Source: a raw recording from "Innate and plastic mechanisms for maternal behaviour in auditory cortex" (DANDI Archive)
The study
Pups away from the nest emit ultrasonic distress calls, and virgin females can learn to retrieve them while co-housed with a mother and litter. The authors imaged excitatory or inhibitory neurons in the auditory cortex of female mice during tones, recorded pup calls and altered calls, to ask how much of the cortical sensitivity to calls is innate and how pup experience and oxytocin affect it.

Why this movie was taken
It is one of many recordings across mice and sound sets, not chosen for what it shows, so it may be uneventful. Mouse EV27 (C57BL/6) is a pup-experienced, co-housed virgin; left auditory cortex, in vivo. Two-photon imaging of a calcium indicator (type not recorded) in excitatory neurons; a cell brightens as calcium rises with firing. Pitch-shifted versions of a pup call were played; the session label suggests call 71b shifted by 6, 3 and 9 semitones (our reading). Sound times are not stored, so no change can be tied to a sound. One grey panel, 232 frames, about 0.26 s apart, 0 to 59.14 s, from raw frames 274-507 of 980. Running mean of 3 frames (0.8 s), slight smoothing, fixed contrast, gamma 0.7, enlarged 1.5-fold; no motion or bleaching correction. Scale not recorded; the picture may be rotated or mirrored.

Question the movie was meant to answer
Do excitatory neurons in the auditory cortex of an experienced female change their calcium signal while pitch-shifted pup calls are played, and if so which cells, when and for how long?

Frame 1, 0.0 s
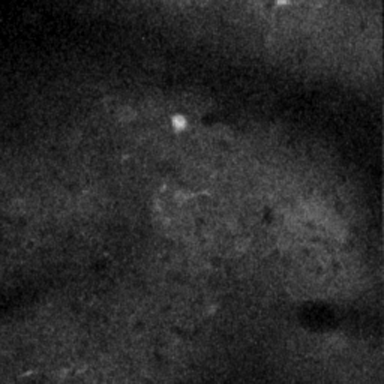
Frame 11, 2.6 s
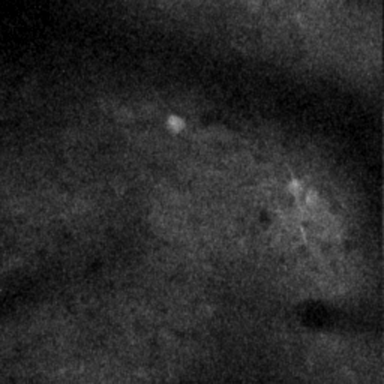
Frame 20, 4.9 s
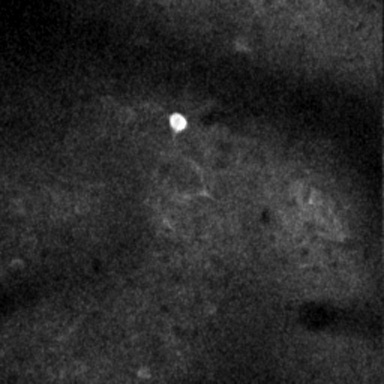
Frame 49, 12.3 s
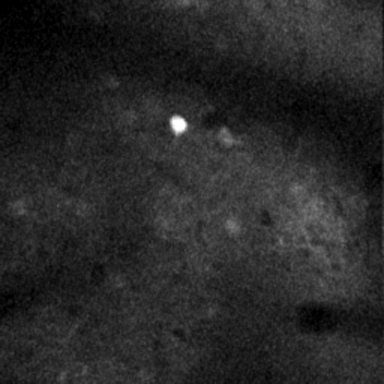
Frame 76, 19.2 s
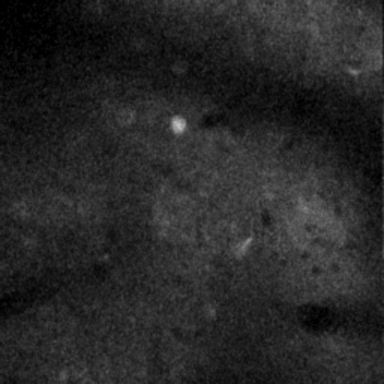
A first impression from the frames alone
A repeatedly flaring dendrite segment lies on the path of the compact neuron's own dendrite, and flares with and without a burst in that soma. Seen: the same short segment is bright at 0.0, 16.6-16.9, 25.1-25.3, 28.4-28.7 and 38.1-39.2 s. At 24.3 s, as the compact neuron bursts, a thin dendrite from its lower side can be traced toward this spot. At 25.3 s the segment is the brightest part of that path, roughly a second after the soma began to rise. At 16.9 and 38.7 s it flares while the compact soma is falling or low. Known: thin dendrites can produce local regenerative calcium events with little somatic spiking. Inference: this may be a local dendritic hot spot of the compact neuron, sometimes recruited with the soma and sometimes alone. The notes left the parent cell open and did not link the segment to this dendrite. A crossing dendrite of another cell, possibly the pyramidal-shaped neuron, is the main rival.

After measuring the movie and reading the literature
Flashing neurite spot not tied to nearby neuron
A tiny piece of nerve-cell branch in one mouse's auditory cortex flashed four times in a minute; a neighbouring neuron's branch passes through the same spot, but the flash joined only one of the three times that branch clearly lit, so its owner is undecided.

Ownership of this segment cannot be settled here: that needs a structural stack, which the record lacks, and unaveraged frames.

Calcium in a dendrite can rise because its soma fired, because local input triggered an event in that branch (established knowledge), or apparently because another cell's neurite lies in the same pixels. The first reader favoured the second for a segment below a compact neuron.

Seen: the segment flares four times, at 16.6, 25.1, 28.4 and 38.2 s, without motion; 0.0 s is marginal. A thin dendrite does lead from the compact soma into it at 24.6-25.1 s, with the link brightening first.

A second recording of the same field, rec_15980524, allowed the reader's own refutation test. Over both, the compact soma rose eight times; the link clearly lit in three, and the segment joined in one of those three. At 55.6 s the lower link rose 5.2 null SD while the segment stayed at -0.4, so it was missed with adequate sensitivity. At 4.9 s the lower link rose only 2.4, so that failure is weaker evidence. The other five rises say little. The segment flared five times; the link proper was lit in one, although its lower end, beside the segment, rose a little in two others, perhaps by spill. The compact soma was not silent throughout: it was still high at 28.4 s and had a small rise about 1 s before the flare in rec_15980524.

The pyramidal-shaped neuron below does no better: one of five flares follows its onsets within 1.05 s, and the apparent bridges are by eye. Coincidence with the compact soma gives p from 0.07 to 1.0 depending on the window, so five events decide nothing.

Inference: a crossing neurite of another cell is somewhat likelier (about 60%) than a local event in the compact neuron (about 25%). Against my reading, the joint event is continuous, and all flare patches look alike.

Processing: one optical plane can overlay neurites at different depths within its thickness, and can cut a through-going neurite into a short streak; this could itself produce the 'hot spot'. The 3-frame mean smears the soma-link-segment order, and gamma and ceiling clip the soma. A 60 s excerpt limits counts. None of these creates the flares themselves.

No sound times are stored, so nothing relates to pup calls. The source paper was not readable. The nearest paper opened, PMC9233502, reports occasional single-branch events in auditory cortex; PMC6821494 reports rare isolated ones in motor cortex. What remains is one undecided segment; interest is low.

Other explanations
1. Local event in the compact neuron's own dendrite, sometimes with its soma, about 25%. For: traced path and similar patch. Against: 2 of 3 link-lit bursts leave the segment dark. Not excluded: local events need not join each burst, but even the spread-back signal is missing there.
2. Pyramidal-shaped neuron's dendrite, about 20% (within the 60%). For: by eye the segment is bridged to it at 28.4 s and at 46.3 s in rec_15980524. Against: a point sampled between them shows no signal (7 and -87 units; the second lies beside a bright soma and falls with it); only 1 of 5 flares is within 1.05 s of its 5 onsets (p 0.34); its bursts at 20.5 s and at 29.7 and 54.8 s in rec_15980524 bring no flare.
3. Axonal or non-neuronal process, or other source, about 12%. Untested; no marker.
4. Motion, focus or splicing artefact, about 3%.

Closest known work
Nearest: PMC9233502 (opened at passages), mouse auditory cortex layer 2/3 dendrites. Same: events occasionally localised to a single branch. Differs: reconstructed cells, known sounds, anaesthetised, fear learning.
PMC6821494 (opened at passages), mouse motor cortex. Same: isolated branch events without proximal activity; rare, most events global. Differs: task, reconstructed arbors, spine resolution.
PMC6974354 (abstract only): soma and dendrite strongly coupled in V1 layer 5.
PMC8815790 (abstract only): false transients from adjacent sources in two-photon movies.
PMC8387235 (opened at passages): maternal behaviour, auditory-cortex photometry; no dendrites in passages seen.
Left as new: only one undecided segment in one field.

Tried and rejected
Motion or focus: rejected. Resolving two crossing structures by centroid, angle or patch correlation: not possible. Direction of signal spread: solo flares at 16.6 and 38.2 s fade down-left (87, 51 units) more than 8-12 px up the link (-1 to 29), but the joint flare also shows 50 down-left, so not decisive. Co-flaring fragment near (195,138): r 0.51 here, -0.09 in rec_15980524, p about 0.07; not shown to be the same cell. Segment fall at 40.5 s (-171 units) is the decaying 38 s flare in the baseline and only means no new flare. My first report gave one coincidence window (p 0.10); a check shows the result depends on the window.
Not available: raw unaveraged frames and the full 980 frames.

